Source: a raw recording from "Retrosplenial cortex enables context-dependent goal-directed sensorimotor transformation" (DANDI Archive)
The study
Thirsty head-fixed mice learn to lick for water within 1 s of a 3 ms single-whisker deflection, but only during one of two background noises, alternating every 20 trials; licking after a 10 ms tone is always rewarded. The authors ask how context changes cortical activity flow from sensation to movement.

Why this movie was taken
It is one of many recordings across mice and contexts, including calcium-insensitive controls; it was not chosen for what it shows. Awake female RD045, GCaMP6f in layer 2/3 excitatory neurons (line inferred). Widefield dF/F of left dorsal cortex through the skull; brighter means more population calcium, but blood volume also alters brightness (no haemodynamic correction applied here). Single cells are not resolved. One panel: anterior right, lateral up, midline along the bottom; the top right corner is outside the brain and can flicker. 200 frames, 0-29.85 s, 0.15 s each (15 raw frames averaged); each pixel's 25th percentile subtracted; -2.0% black, +4.9% white. Pink noise (whisker rewarded). Whisker deflections at 2.9 and 16.5 s (first licks ~3.2, ~16.8 s; water); no-stimulus trial at 26.5 s (lick ~26.9 s, no water). Other movements are not listed.

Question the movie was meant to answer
Does dorsal cortex brightness change around whisker deflections and licks, where, and in what order?

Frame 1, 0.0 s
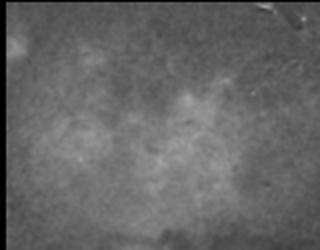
The left dorsal cortex of an awake, thirsty mouse is in its ongoing state, 2.9 s before the first whisker deflection. Layer 2/3 excitatory neurons carry GCaMP6f, so each patch pools calcium from many cells and their neurites. Whisker input normally passes through brainstem and thalamus to barrel cortex, which excites secondary somatosensory and whisker motor cortex. Frontal motor areas and their brainstem targets help drive licking. Pink noise now makes the whisker stimulus rewarded, and the recording asks where activity rises after the touch and how it relates to the lick. At 0.15 s per frame, with GCaMP6f's own rise and decay, the first sensory steps will probably blur together.

The cortex is neither silent nor strongly recruited. Modest signal covers central and medial cortex, probably including limb somatosensory and adjoining motor territory, with a second broad patch in posterior, probably visual, cortex and small foci more laterally. Anterior and far-lateral cortex sit nearer their own low baseline. This mosaic fits spontaneous activity or small unlisted movements, though blood volume could contribute, and the narrow dark marks are probably vessels. One frame cannot show whether these patches are rising or fading.

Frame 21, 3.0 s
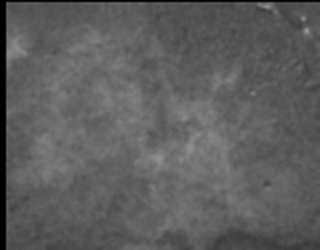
Before the touch, the cortex runs through spontaneous population activity that is never the same for long. Patches in posterior and central-medial cortex brighten, fade and shift within about half a second, which suits brief shared bursts of layer 2/3 firing, perhaps tied to unlisted whisking or posture changes. The central-medial patch keeps returning to roughly the same place, so that network, probably limb somatosensory and adjoining motor cortex, seems repeatedly engaged. By 2.5-2.7 s most of the cortex has quietened to its lowest level so far, apart from a small posterolateral focus.

At 3.0 s, about 0.1-0.2 s after the deflection and before the lick, much of the cortex recovers slightly while posterior cortex does not. The rise is largest along a strip through whisker primary and secondary somatosensory cortex, where it gains about 0.55% in one step, the biggest single step there so far. That place and delay fit the arrival of whisker input. The strip stands out only a little from neighbouring areas, and its level is still below a spontaneous peak at 1.2 s, so the link to touch is likely but not certain. Frontal cortex remains low, showing no strong preparation for the lick.

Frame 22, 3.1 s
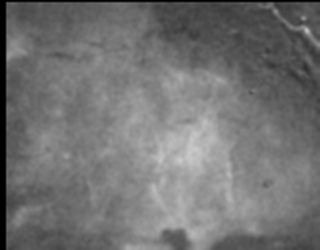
Within about 0.15 s, much of the left dorsal cortex becomes more active, in the window between whisker touch and first lick. Layer 2/3 populations in central-medial cortex, probably limb somatosensory and adjoining motor areas, rise most, and medial frontal cortex around the whisker motor area rises almost as much, to about 2%. Whisker somatosensory cortex gains a further 0.6%, and tongue and jaw somatosensory cortex about 0.9%; posterior cortex brightens more weakly and far anterolateral cortex stays low. Coming one step after the small rise in whisker somatosensory cortex, this spread suits touch reaching motor areas while movement starts; in other mice, whisker deflection excites the primary and secondary whisker areas first and motor areas soon after (PMC8285666). The order here rests on one step, and this average may include the lick's start near 3.2 s.

A fresh spontaneous burst remains possible. Sharp lines along vessels and the brain's edge show slight tissue movement. In a calcium-insensitive control, movement also brightens medial cortex within one frame but darkens or spares the central core. Calcium therefore best explains the central rise, while the medial frontal part is less certain.

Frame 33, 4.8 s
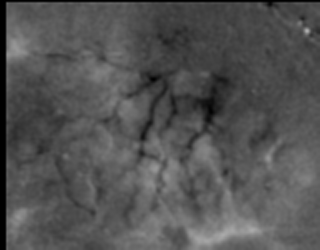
Licking is now accompanied by strong, focal recruitment of central-medial cortex, probably limb somatosensory and adjoining motor areas. By 3.3 s, about 0.1 s after the first lick, layer 2/3 calcium there has already surged from the site that led the earlier rise; it exceeds the display range at 3.5-3.9 s, so its exact peak is hidden. Tongue and jaw somatosensory cortex, just lateral to it, rises in step to about 3% and holds until 3.9 s, while medial frontal cortex reaches 2-3%. This timing fits movement and its sensory feedback, from tongue, jaw and perhaps forelimb, better than the touch alone, though reward could contribute. Whisker primary and secondary somatosensory cortex instead dip by 3.5 s and peak at 4.2-4.4 s, as the core falls, too late for a first touch response and perhaps from whisking.

The surge ebbs by 4.2 s, breaks into two patches by 4.5 s and is gone by 4.8 s. Branching surface vessels begin to darken around the active area by about 4.5 s and are plain by 4.7 s, probably as arteries dilate and their blood absorbs more light. This hyperaemia appears about 1.4 s after the surge began, so falling activity and rising blood volume probably both contribute to the dimming.

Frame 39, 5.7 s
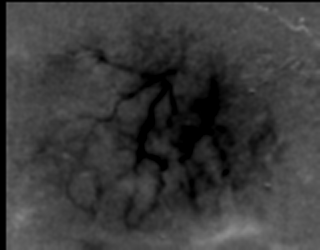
The cortex is now in the vascular aftermath of its lick-related surge: blood inflow keeps growing although the calcium peak passed almost 2 s ago. The surface vessels, probably middle cerebral artery branches running from lateral cortex toward the midline, are already dark at 4.8 s where they cross and flank the active core, and they darken further to about 5.1 s. A posterolateral branch, farther from the core, follows later. Medial and lateral branches otherwise darken within 0.15-0.3 s of each other, so no clear lateral-to-medial order is resolved. An early start near the active tissue would suit the retrograde dilation measured in awake mice, where arterioles signal upstream to surface arteries (PMC7481125), though tissue movement blurs the exact onsets. By 5.6-5.7 s the tissue between the vessels dims too, most strongly in the anterior part of central cortex, while posterior and far frontal cortex change less.

This centring on the recruited area fits neurovascular coupling, in which active neurons and their neighbours trigger arteriole dilation and haemoglobin absorbs more light. Vessels near the display's black limit look wider than they are, so diameter cannot be read directly. The darkness therefore does not show that neurons are silenced, although calcium has probably fallen as well. Small medial patches that briefly stand out near 5.4 s may be residual activity, but no new strong surge appears.

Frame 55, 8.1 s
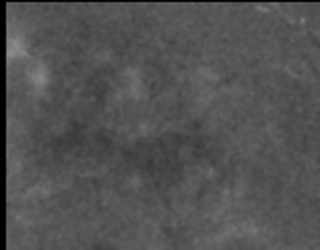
The hyperaemia peaks and then clears, returning the cortex to about its pre-touch state. Near 6.0-6.2 s, some 2.4 s after the calcium peak, the tissue between the arterial branches darkens until most of central cortex reaches the display's black limit. Blood has probably spread from surface arteries into the penetrating vessels and capillaries of the recruited area. By 6.5 s the posterolateral branches are already fading. By 6.9 s mainly the central branches and anterior central tissue stay dark, and by 8.1 s the vessel pattern is gone. Arterioles have probably regained tone while the extra blood drained away, so this brightening is mostly haemodynamic recovery rather than renewed firing.

An exception is a central patch between whisker and limb somatosensory cortex, which jumps by about 0.7% within one step at 7.8 s and then fades. So abrupt a rise fits a local burst of layer 2/3 firing better than draining blood, and shows that spontaneous activity is returning. A small far posterolateral patch, seen from about 6.2 s, lies at the edge of the field and keeps a fixed shape, so tissue movement as well as activity could make it stand out; a neighbour joins it by 8.1 s.

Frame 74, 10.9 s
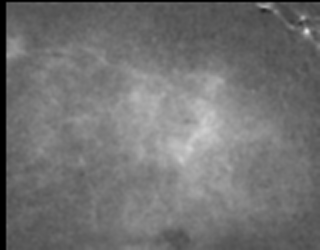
The cortex generates two large activity episodes between trials, with no whisker stimulus or listed lick to account for them. From 8.4 s a small central population of layer 2/3 neurons brightens. At 8.7 s activity jumps across anterior central cortex, between limb and tongue or jaw somatosensory areas, where the core gains about 1.5% in one step and holds until 8.9 s. Vessel and brain-edge lines sharpen strongly in that same step, so a brief unlisted movement probably accompanies the burst. By 9.0 s it has become a weaker, uneven arc from posterior into anterior central cortex, and it breaks into remnants by 9.6 s. Posterior-central cortex dims at 10.1 s but recovers within about 0.4 s, without the branching vessel pattern seen earlier, so a lull in calcium explains this better than hyperaemia alone.

By 10.9 s a broader rise engages most of the cortex, strongest in an oblique band of anterior central cortex that also took part at 8.7-9.0 s; far anterolateral cortex stays low. Tongue and jaw somatosensory cortex reaches about 2.5%, and vessel and edge lines sharpen slightly, so an unlisted orofacial or body movement may accompany this rise, alongside an arousal change. Because such broad recruitment occurs without a touch, the rise at 3.1 s cannot be taken as touch-specific as a whole.

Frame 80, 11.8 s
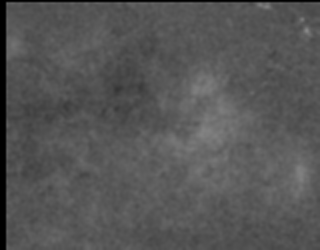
The untriggered episode narrows from a broad cortical state into a focused burst, then collapses within about a second. At 11.1 s layer 2/3 calcium peaks in anterior central cortex, farther forward than the surge during licking, between limb and tongue or jaw areas. Tongue and jaw somatosensory cortex reaches about 2.9%, nearly as much as after the first lick, so an unlisted orofacial movement is a good candidate cause. Posterior cortex is already dimming by 11.3 s while this core stays bright, so the recruited areas disengage at different times. The core fades steeply after 11.4 s, leaving a lateral remnant and weak medial signal by 11.8 s. A drop this fast fits firing that has largely stopped, followed by GCaMP6f decay.

A small far frontal patch, probably in secondary motor cortex, is faint at 11.3 s but stands out at 11.7 s as the core wanes. It could reflect late motor activity, though no listed lick accompanies it. The slight sharpening of vessel lines also fades, so any movement was probably brief. Posterolateral cortex dims diffusely, without branching arteries; a lull in calcium probably explains this, though early blood inflow could contribute.

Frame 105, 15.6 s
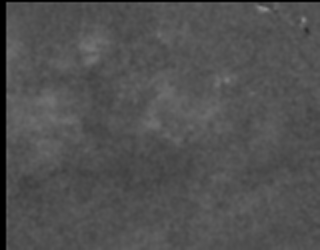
The cortex produces a third large untriggered episode, then a deep, brief trough, and settles about 0.9 s before the second touch. A small anterior central focus brightens at 12.2-12.3 s, shifts to a weaker central-medial focus by 12.5 s and is gone by 13.1 s, when lateral central cortex dims. At 13.4 s layer 2/3 calcium surges in the central core, probably limb somatosensory and adjoining motor cortex, which peaks near 3.7% at 13.5 s with a weaker medial and frontal rise. Sharp vessel and brain-edge lines appear in the same step, so an unlisted movement probably accompanies it. Activity then passes backward: by 13.8 s the core is waning and an arm reaches posterior cortex, and whisker somatosensory and posterior cortex peak at 14.0-14.1 s.

The core's surge is over by 14.4 s, and by 14.9-15.0 s it is the darkest region. This match and a delay of about 1.4 s fit hyperaemia, but the shadow is diffuse, no branching arteries stand out and recovery is nearly complete by 15.6 s, much faster than after the first lick. A calcium lull probably contributes. Only faint posterior, lateral and central patches remain, giving the coming touch a fairly quiet background, though residual blood-volume changes may persist.

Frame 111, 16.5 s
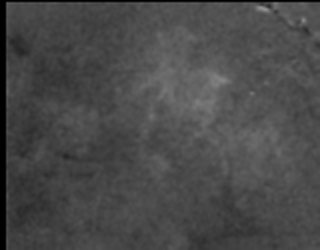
The cortex leaves its brief quiet state before the second touch, so the fairly quiet background I expected at 15.6 s does not last. From 15.8 s, layer 2/3 calcium builds in central cortex, and by 15.9 s it forms an oblique band reaching anterolaterally. The band's posterior-medial part then wanes, while the remainder settles over tongue and jaw somatosensory cortex, where signal doubles to about 0.9% and stays there until the touch. Unlisted mouth or face movement is a likely cause. A separate posterior population, probably visual or parietal, rises at 16.1 s, peaks near 16.2 s and has nearly faded by 16.5 s. A weak frontal patch, probably motor cortex, emerges by 16.4 s.

Brain-edge and vessel lines sharpen abruptly at 15.9 s and persist, so a small unlisted movement or posture change probably accompanies this sequence. Posterior and medial cortex dim in the same step, perhaps partly from that tissue shift. The lateral and frontal signals precede the touch at 16.5 s, and the current frame shows no clear added response, so neither can be credited to it.

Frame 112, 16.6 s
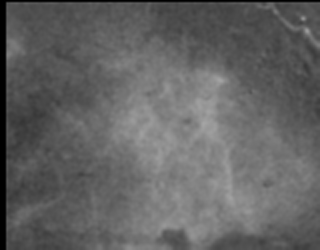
Within one 0.15 s step of the second touch, and before the first lick near 16.8 s, much of central and medial cortex becomes more active. Layer 2/3 signal rises most in medial frontal cortex around the whisker motor area, by about 2%, and by 1.0-1.4% in central-medial, medial and whisker somatosensory cortex; the core does not yet lead. These areas were dim before the touch, so this is more than a continuation of the earlier activity over tongue and jaw cortex, whose bright anterior tip barely changes. Posterior cortex rises less, and far anterolateral cortex stays low or dims slightly.

The pattern resembles the one at 3.0-3.1 s, with whisker somatosensory cortex again rising before the lick, so a contribution from touch is likely. It is not proof, since broad rises came without a touch. Whisker somatosensory and motor cortex appear in the same step, so no sensory-to-motor order is resolved. Vessel and brain-edge lines switch from dark to bright, so the tissue shifted and a movement, perhaps whisking or mouth opening, probably accompanies the rise. Such movement brightens medial cortex even in a calcium-insensitive control, so part of the medial frontal rise may not be calcium.

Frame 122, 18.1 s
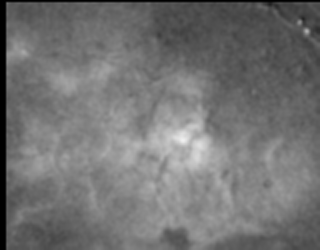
Licking again recruits central-medial cortex, probably limb somatosensory and adjoining motor areas. By 16.8 s, as the first lick begins, layer 2/3 calcium is surging there, and medial frontal and tongue and jaw cortex rise to about 2.5%. The core eases slightly, peaks near 17.4 s, shrinks to an anterior focus by 17.7 s and then surges again, to an equal peak at 18.0 s. This second surge is cortex-wide: from 17.7 to 18.0 s whisker somatosensory and medial cortex climb to about 2.4%, and posterior cortex rises by more than 2% to its highest level so far. By 18.1 s the core has become two adjoining patches. A renewed bout of licking, drinking or body movement would fit, although only the first lick is listed. Sharp vessel and edge relief, strongest near 17.3-17.6 s and returning at 18.0 s, suggests movement and makes fine detail there unreliable.

Before that, posterior cortex does the reverse of the core, dimming until about 17.3 s. That is too fast for hyperaemia alone, so reduced firing or tissue shift is more likely. A lateral patch near secondary whisker somatosensory cortex emerges by 17.4 s, too late for a first touch response. Thin dark lines beside the core at 18.1 s may mark early arterial dilation.

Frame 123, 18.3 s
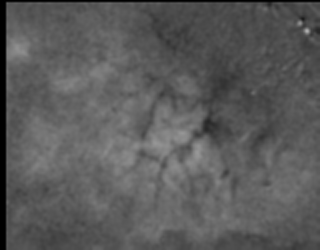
The second surge in central-medial cortex collapses as its blood supply responds. Within one 0.15 s step, the two bright patches of layer 2/3 activity fade close to the surrounding level, while a branching artery, probably from the middle cerebral supply, darkens from the core's anterolateral edge toward the midline. This comes only about 0.3 s after the last calcium peak but some 1.6 s after the surge began, close to the delay from surge onset in the first trial, and supports the same neurovascular coupling. The blood response therefore seems timed from the start of the activity rather than from its peak. Firing has probably fallen, but such a steep drop likely also includes light absorbed by incoming blood. The brain-edge line fades as well, so slight tissue resettling or less movement may contribute.

The main branch runs through the gap between the two patches, so the break-up I described at 18.1 s may be partly an artery crossing one active area, rather than two separate populations. Posterolateral patches outlast the core, though weakly, so activity there follows a different time course.

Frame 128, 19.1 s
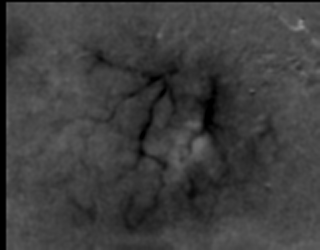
The second hyperaemia spreads through the arterial tree while a small part of the recruited cortex becomes active again. From 18.5 to 18.6 s the trunks crossing and flanking the core, probably middle cerebral artery branches, darken steeply. The posterolateral branch and finer medial branches follow by 18.6-18.8 s. Darkening thus spreads outward from the recruited area in both directions, as in the first trial, rather than running from lateral to medial; this suits dilation that begins near active tissue and travels to upstream surface arteries.

At 18.8 s, patches in anterior central cortex brighten within one 0.15 s step despite the incoming blood. Arteries rarely constrict that fast, so a brief new burst of layer 2/3 firing is more likely, perhaps from continued licking or another unlisted movement. A brain-edge shift in the same step means tissue movement could contribute. The burst eases but persists to 19.1 s, so the collapse I described at 18.3 s was not final. Its patches again flank a thin dark branch, supporting one active area crossed by a vessel. A far posterolateral patch turns from bright to dark in the same step as the edge shift, so tissue movement explains that as well as a fall in firing would.

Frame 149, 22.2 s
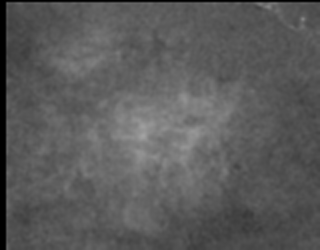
The second hyperaemia peaks and clears, and the cortex returns to spontaneous activity. By 19.5 s the anterior central burst is lost beneath spreading darkness, probably because its firing ends as blood fills the surrounding tissue. Central cortex is darkest near 19.8 s, though much less of it reaches the black limit than after the first lick. By 20.1 s the sharp branches give way to a diffuse shadow, deepest in anterior central cortex, and by 20.7 s even this is gone, about 2.7 s after the last calcium peak. Arterioles have probably regained tone while the extra blood drained. The sequence broadly repeats the first trial, supporting a reproducible vascular response.

Posterior, probably visual, cortex has its own rhythm: a patch brightens at 20.1 s and is gone by 20.7 s, then a separate posterolateral one appears by 21.1 s. By 22.2 s layer 2/3 calcium rises broadly across central cortex, without a listed touch or lick or a clear edge shift. Spontaneous recruitment is most likely, though a small blood-volume undershoot could add brightness.

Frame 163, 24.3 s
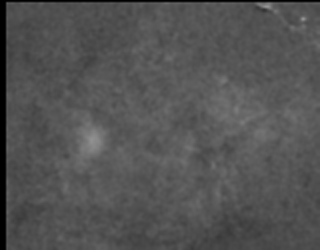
The cortex passes through a long spontaneous episode, then settles and leaves one small posterior population active. Central layer 2/3 calcium dips at 22.5 s and rises again by 22.9 s; a reversal this quick favours changing neural activity over the blood-volume undershoot I suggested at 22.2 s. By 23.3-23.6 s the rise covers most of central, posterior and medial cortex, while a compact anterior central focus, probably limb sensorimotor cortex, stays brightest until 24.0 s.

This broad, moderate recruitment, without strong vessel or edge relief, suggests a change in arousal more than a large movement, though a small one could go unseen. Most activity fades between 23.6 and 24.3 s, without a branching arterial pattern, so reduced firing and GCaMP6f decay probably dominate. A posterior focus, perhaps visual or parietal cortex, was already present at 23.6 s and now stands alone, so local activity there outlasts the shared episode. The rest is quiet about 2 s before the no-stimulus trial.

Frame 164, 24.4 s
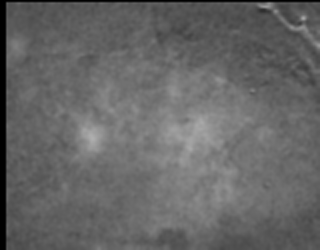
The cortex leaves its lull almost at once: within one 0.15 s step, layer 2/3 calcium rises across much of central and medial cortex, without a listed touch or lick. The rise is strongest in central cortex, probably limb somatosensory and adjoining motor areas, and extends more weakly toward medial frontal cortex, while far anterolateral cortex dims slightly. Blood volume rarely changes this fast, so renewed firing best explains the broad rise. The brain-edge line sharpens in the same step, so a small unlisted movement, perhaps whisking or posture, probably accompanies it; tissue shift may add fine detail.

The posterior focus, perhaps visual or parietal, keeps its place and brightens only slightly. Central cortex has its own separate peak, so the frames show no wave spreading from that focus, although 0.15 s sampling could miss one. A faint far posterolateral patch also appears. The quiet I noted at 24.3 s was therefore only a brief pause, about 2 s before the no-stimulus trial.

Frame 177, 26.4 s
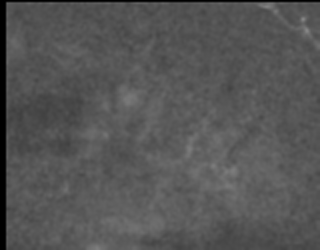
The cortex runs through two more spontaneous bursts and then falls quiet just before the no-stimulus trial. Layer 2/3 calcium peaks at 24.6 s in central cortex, probably limb somatosensory and adjoining motor areas, and by 24.8 s it has eased into two patches. The brain-edge line is already fading as this core keeps rising, so tissue shift does not explain it. The posterior focus still stands apart at 24.6 s and has nearly gone by 24.8 s, which suggests a separate population. Activity becomes diffuse by 25.5 s, and central cortex is recruited again at 25.8 s.

A posterolateral population brightens at 25.7 s, one step before this second burst, and outlasts it: central cortex collapses by 26.1 s, while this patch persists until then and is lost by 26.4 s. A dark line crosses it, probably a vessel over one active area. Posterior cortex dims without arterial branching, so a calcium lull is likelier than hyperaemia.

At 26.4 s only weak patches remain. Frontal cortex shows no clear build-up about 0.5 s before the unprompted lick, though the returning brain-edge line may mark slight movement.

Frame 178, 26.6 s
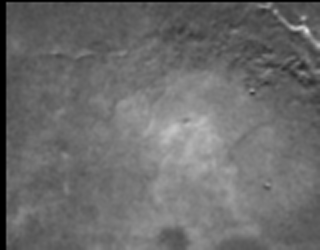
Without any whisker touch, the cortex enters a state partly like the one that followed both touches, about 0.3 s before the unprompted lick. Within one 0.15 s step, layer 2/3 calcium rises over central and medial cortex, strongest in a central core, probably limb somatosensory and adjoining motor areas. It extends more weakly into medial frontal, whisker somatosensory and posterior cortex, while far anterolateral cortex stays low.

The shared core favours a movement-related or lick-preparatory state over touch as its cause. The match is incomplete, however. The core leads clearly here, whereas after the touches whisker somatosensory cortex and medial frontal cortex around the whisker motor area took a larger share of the first step. A modest touch contribution therefore remains possible. A spontaneous burst is also possible, since similar rises occurred without a listed lick.

The brain-edge line, lateral vessels and anterolateral surface all gain sharp relief together, so the mouse is probably already moving, perhaps whisking or shifting posture before tongue contact. Two dark midline patches also appear too quickly for ordinary hyperaemia; tissue shift near large midline vessels probably contributes.

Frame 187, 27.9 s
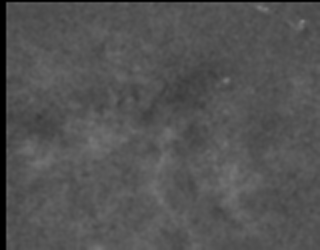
The unrewarded lick comes with a cortical burst that is weaker and shorter than the surges after both watered licks. Layer 2/3 calcium in central cortex, probably limb somatosensory and adjoining motor areas, is already high at 26.6 s and holds a plateau near 2.9% at 26.7-26.9 s; since it rose about 0.3 s before the lick, tongue contact cannot have triggered it. By 27.2-27.3 s the core has eased while activity is broader: whisker somatosensory, anterior motor, posterior and medial cortex reach their own peaks then, after the lick, and tongue and jaw cortex stays near 2.2%. Activity then fades, with a posterolateral patch outlasting the centre to 27.6 s.

In both rewarded trials the core exceeded 4.5% and stayed high for about a second after the lick. Water, drinking or continued licking may have sustained those surges. Water is not required, though: in another recording from this mouse, an unrewarded lick after a whisker deflection brought a similar strong, second-long surge. Lick counts are not listed. Edge relief has largely faded by 27.0 s, which fits a shorter movement.

By 27.9 s lateral central cortex is darkest, about 1.1 s after the plateau. Early hyperaemia may contribute, but without clear arterial branching, falling calcium probably explains much of the dimming. A midline dark patch outlasts the edge relief, so tissue shift alone may not explain it.

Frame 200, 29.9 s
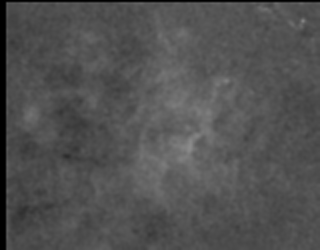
The cortex returns to spontaneous activity after the unrewarded lick, with different regions rising and falling at different times. A medial frontal patch, probably whisker or secondary motor cortex, brightens at 28.2 s and fades by 28.5 s, as posterior cortex dims deeply. That trough is diffuse and turns into a bright patch by 29.3 s, so reduced layer 2/3 firing explains it better than hyperaemia. Anterior central cortex, around the tongue and jaw somatosensory area, recovers first, at 28.8 s; activity then spreads and concentrates in the central core by 29.6 s, without a listed touch or lick, and ebbs by 29.9 s.

No arterial darkening follows the unrewarded burst, which weakens the early hyperaemia I considered at 27.9 s. Instead, a thin branching line in the core brightens and outlasts the surrounding activity, perhaps a vessel holding less blood, though tissue shift is possible. Lick-related recruitment thus uses territory that is also repeatedly active on its own, so its appearance alone cannot identify a touch or a lick.

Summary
Layer 2/3 excitatory populations across the left dorsal cortex repeatedly share bursts of calcium, most strongly in central-medial cortex, probably limb somatosensory and adjoining motor areas, with tongue and jaw somatosensory cortex rising beside it. Broad rises followed both touches (3.0-3.1 and 16.6 s), but a partly similar one came at 26.6 s without touch, before an unprompted lick. Others came without any listed event, near 8.7, 11.1, 13.5, 22.9-23.6, 24.6 and 25.8 s, several with signs of movement. During the watered licks the central core surged, saturating at 3.5-3.9 s and peaking twice, at 17.4 and 18.0 s; the second peak spread across posterior cortex. The unrewarded burst was weaker, with a plateau at 26.7-26.9 s.

Blood supply responded about 1.3-1.6 s after each watered surge began. Arteries in and around the core, probably middle cerebral branches, darkened first, then a more distant posterolateral branch and the tissue, probably because dilation brought in more light-absorbing haemoglobin. Darkening was deepest near 6.0 and 19.8 s and cleared by 8.1 and 20.7 s. Posterior populations kept partly separate timing, as at 24.3 s, when one stood alone.

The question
The movie answers partly. After the first deflection, whisker primary and secondary somatosensory cortex rose slightly more than their surroundings at 3.0 s, then medial frontal and central-medial cortex at 3.1 s, then the core and tongue and jaw cortex from 3.3 s, with the lick. After the second, whisker somatosensory and medial frontal cortex rose together at 16.6 s, and the core led from 16.8 s. Arterial darkening came last (4.5-6.2, 18.1-19.8 s).

The broad rise is not touch-specific: the core also rises before the unprompted lick (26.6 s) and without listed licks (10.9, 13.4, 24.4 s). The whisker-area step is more suggestive of touch, but it is small, rests on two trials and is blurred by 0.15 s averaging. Medial frontal brightening may include tissue movement, since a calcium-insensitive control shows it too; the central core does not brighten there. Blood signal is uncorrected, and only one context is shown, so context effects cannot be judged.

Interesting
1. Branching arterial darkening follows both watered surges but not clearly the shorter untriggered bursts near 11.1 and 13.5 s; the second left only a diffuse shadow. Blood inflow may depend on burst size and duration, or on arousal. Drinking is not needed, because the same mouse showed arterial darkening after an unrewarded lick in another recording. Confidence is moderate. Reflectance or calcium-insensitive imaging, with pupil and heart rate, would test this.

2. The core stays active for about a second after the watered licks but not after 26.9 s. Continued licking, swallowing, body movement or reward could sustain it. Water itself is doubtful as the cause, since that other unrewarded lick brought a second-long surge. Confidence is low. Lick counts and video on rewarded and withheld trials would separate these causes; tongue or forelimb mapping would identify the area.

3. Posterior populations oppose, join or outlast the centre: dimming at 17.3 s, peaking with it at 18.0 s, following it at 14.1 s and standing alone at 24.3 s. These may be visual or parietal networks following different inputs. Confidence is moderate for separate timing, low for identity. Retinotopic mapping and seed-based correlations after haemodynamic and motion correction would test this.

